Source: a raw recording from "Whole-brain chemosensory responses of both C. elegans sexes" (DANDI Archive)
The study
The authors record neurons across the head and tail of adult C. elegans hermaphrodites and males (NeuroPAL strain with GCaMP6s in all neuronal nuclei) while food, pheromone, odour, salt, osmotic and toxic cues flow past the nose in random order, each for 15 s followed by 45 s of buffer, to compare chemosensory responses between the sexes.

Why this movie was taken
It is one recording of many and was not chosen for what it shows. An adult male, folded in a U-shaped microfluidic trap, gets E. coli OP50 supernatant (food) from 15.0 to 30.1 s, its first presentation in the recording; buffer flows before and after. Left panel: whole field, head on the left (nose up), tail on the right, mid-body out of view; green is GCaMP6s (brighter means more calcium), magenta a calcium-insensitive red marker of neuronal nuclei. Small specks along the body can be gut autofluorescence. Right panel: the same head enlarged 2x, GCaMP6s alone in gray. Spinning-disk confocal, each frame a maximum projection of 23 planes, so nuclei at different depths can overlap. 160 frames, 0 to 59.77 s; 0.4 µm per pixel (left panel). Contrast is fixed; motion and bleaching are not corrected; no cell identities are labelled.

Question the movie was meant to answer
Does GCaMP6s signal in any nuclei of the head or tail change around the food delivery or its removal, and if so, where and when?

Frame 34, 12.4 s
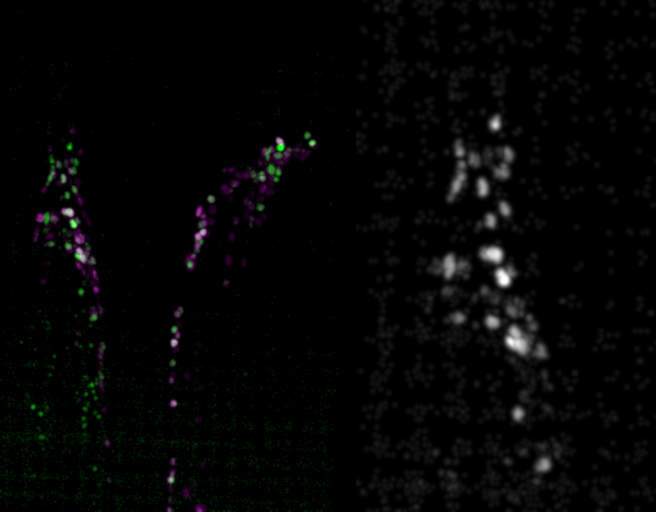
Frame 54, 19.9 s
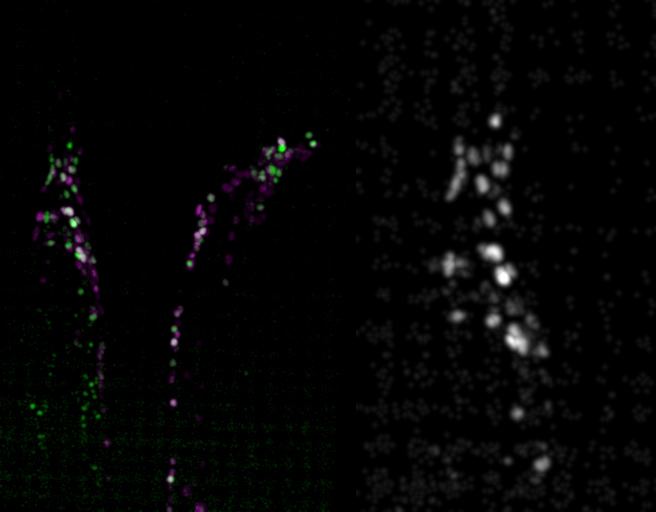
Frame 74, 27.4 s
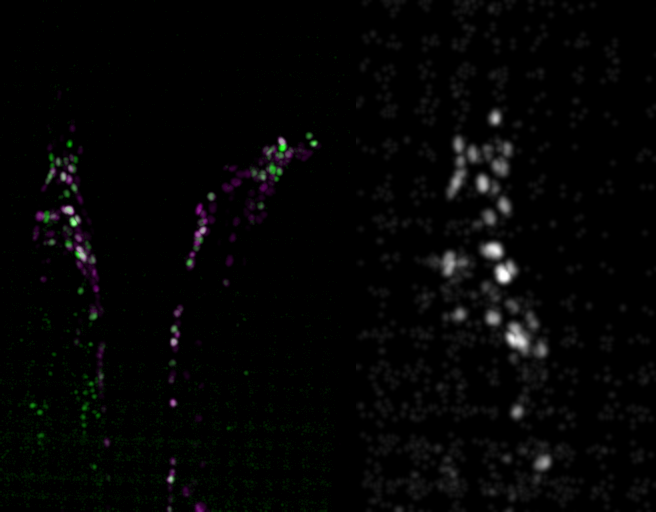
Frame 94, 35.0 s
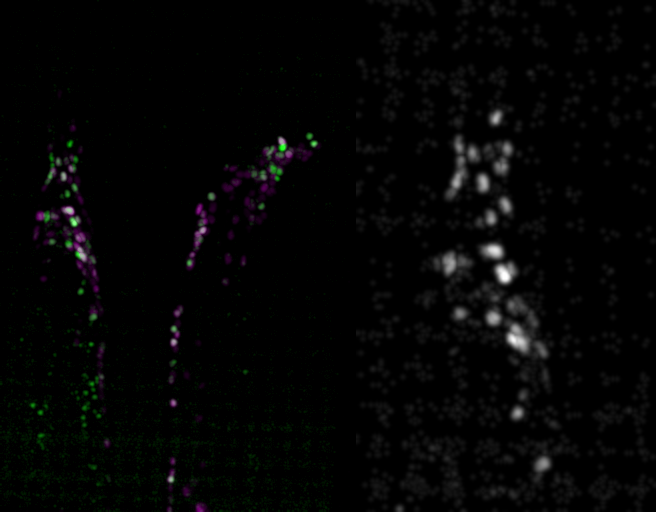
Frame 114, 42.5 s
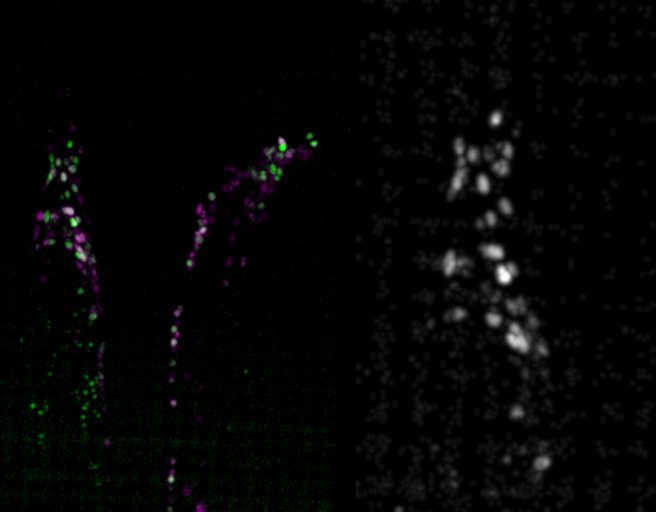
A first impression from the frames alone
A head neuron follows the food pulse on and off without adapting. Seen: the nucleus is almost invisible before food, starts rising about 1.2 s after arrival, stays on with at most slight fading, starts falling about 1 s after removal and is gone by 35 s. In the close-ups it is visible beside the oval cell from 18.4 to 27.4 s and absent from about 33.8 s. Similar lags at both edges and a flat plateau look like tonic encoding of food presence, not an onset burst. Inference: part of the lag is fluid exchange and indicator delay. It is one presentation of an unidentified cell.

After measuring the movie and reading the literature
A front head neuron tracks the food pulse
In each of three male worms given food fluid, at least one nucleus at the back of the front-most group of head neurons lights up about a second after the food arrives and goes dark within seconds after it leaves, holding nearly steady in two worms and fading in the third, and the change is larger in the colour channel said not to sense calcium.

What is missing comes first: no male buffer control, hermaphrodite food movie, later food pulse, z-plane or cell identity was available. The claim is limited to first food pulses in three males.

In this movie a nucleus beside the bright oval cell does appear with food and vanish after it. In the gray channel it is not a flat plateau: it fades about 6% per second and is first detected 2.7 s after the switch. The same nucleus rises tenfold in magenta, described as calcium-insensitive, starting at 1.2 s, holding at 0.98 to 0.90 of peak, and reaching half-off at 2.5 s. The first reader's timing and steadiness are true of magenta only.

An inert marker doing this would suggest that the nucleus moved into view. Every frame is a maximum projection, so that could in principle produce an on/off. Against it, sixteen other anterior peaks changed by 0.86-1.16 while the target changed 9.2-fold, and windows shifted by more than 5 s score at most 1.75 against 6.5. A dimmer second spot also follows food, in magenta only.

The transient occurs in 3 of 3 males: 10-, 18- and 8-fold, half-on at 2.0-2.2 s. In one, two touching nuclei come on together among steady neighbours. No anterior nucleus exceeds 1.3x at that window in two buffer movies and one copper movie, but all three are hermaphrodites. Both buffer movies also contain a different, front-most nucleus that steps up during the switch, so flow alone can drive sustained signals somewhere. A near-flat plateau is present in 2 of 3 males, in magenta; the third drops to 57%, and in green all three fade. 'Without adapting' is therefore too wide.

Why magenta? I infer, at about 60%, that it really carries GCaMP6s and that green is largely another label with spillover: correlated dynamic nuclei show a median green-on-magenta slope of 0.065-0.115 with a large constant offset. The broader test was mixed: magenta was more dynamic in 62 of 95 nuclei, green in 33. The practical point does not depend on which is right: magenta cannot be used here as a stable reference until raw channel labels are checked.

Biologically this is best read as a food-ON sensory-type neuron, at about 80%. Calcium as the cause, the cue in the supernatant and the identity are untested; BAG is a guess from position and its CO2 plateau. Bacteria-ON sensory neurons are already known from whole-head imaging (PMC13661047). What is left is the anterior site and sustained shape in males, which the source paper, which I could not read, may already plot.

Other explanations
(1) Nucleus entering and leaving the stack or the maximum projection with food (about 10%): would move both channels together, as expected if magenta were truly inert. Against: steady close neighbours in main and 16066985, 3 of 3 at the same site and lag. Not excluded without z-planes. (2) Flow-switch response (about 7%): a different, front-most nucleus rises about 1.6-2x during the switch in 2 of 2 buffer movies (16066959 at 88,341; 16066957 at 154,288), so switch-driven sustained signals exist, at another site and in the other sex. (3) Fluorescent fluid (<2%): background near the nose is flat, signal is nucleus-shaped. (4) Onset burst with slow decay: hard to square with 2 of 3 flat magenta plateaus; possible in the third, and in green. (5) Identity and cue: BAG is a guess from anterior position and its CO2 plateau (PMC3115024); IL2, CEPV, CEM and others remain. Metabolite, gas, salt and osmolarity of the supernatant are not separated.

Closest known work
Nearest: PMC13661047 (opened, checks, passages): whole-head GCaMP imaging with bacterial pulses and buffer-to-buffer controls; ON and OFF sensory clusters, changing within about 1 s, maximal within about 15 s. Same: food-ON response with short lag. Left as new here: the anterior-group site, males, and plateau shape, none found in the passages read. PMC3115024 (opened, a check, passages): BAG peaks then holds a plateau until CO2 is removed. Same: sustained then prompt return. Differs: identified cell, CO2 gas. PMC13690342 (opened, a check, passages): NeuroPAL/GCaMP6s imaging of 1-octanol responses; different cue. PMC11228852 (opened, a check, passages): a NeuroPAL+GCaMP6s strain has tagRFP-T and some cyOFP/mNeptune; bears only on the channel question.

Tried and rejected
A first script failed on an import. Other anterior difference-map spots (head panel 166,495; 174,462; oval cell) ramp from before 15 s with drift and were dropped. Unregistered fixed-pixel ratios are affected by early motion and were remeasured. Whole-field magenta differences were dominated by edges. The shifted-window null, missing from the first version, has now been run and supports the timing. The channel test over all dynamic nuclei came out mixed (62 against 33 of 95), so the swap was lowered from 75% to 60%. Anterior-group boxes were drawn by eye for each movie. Literature searches: checks.

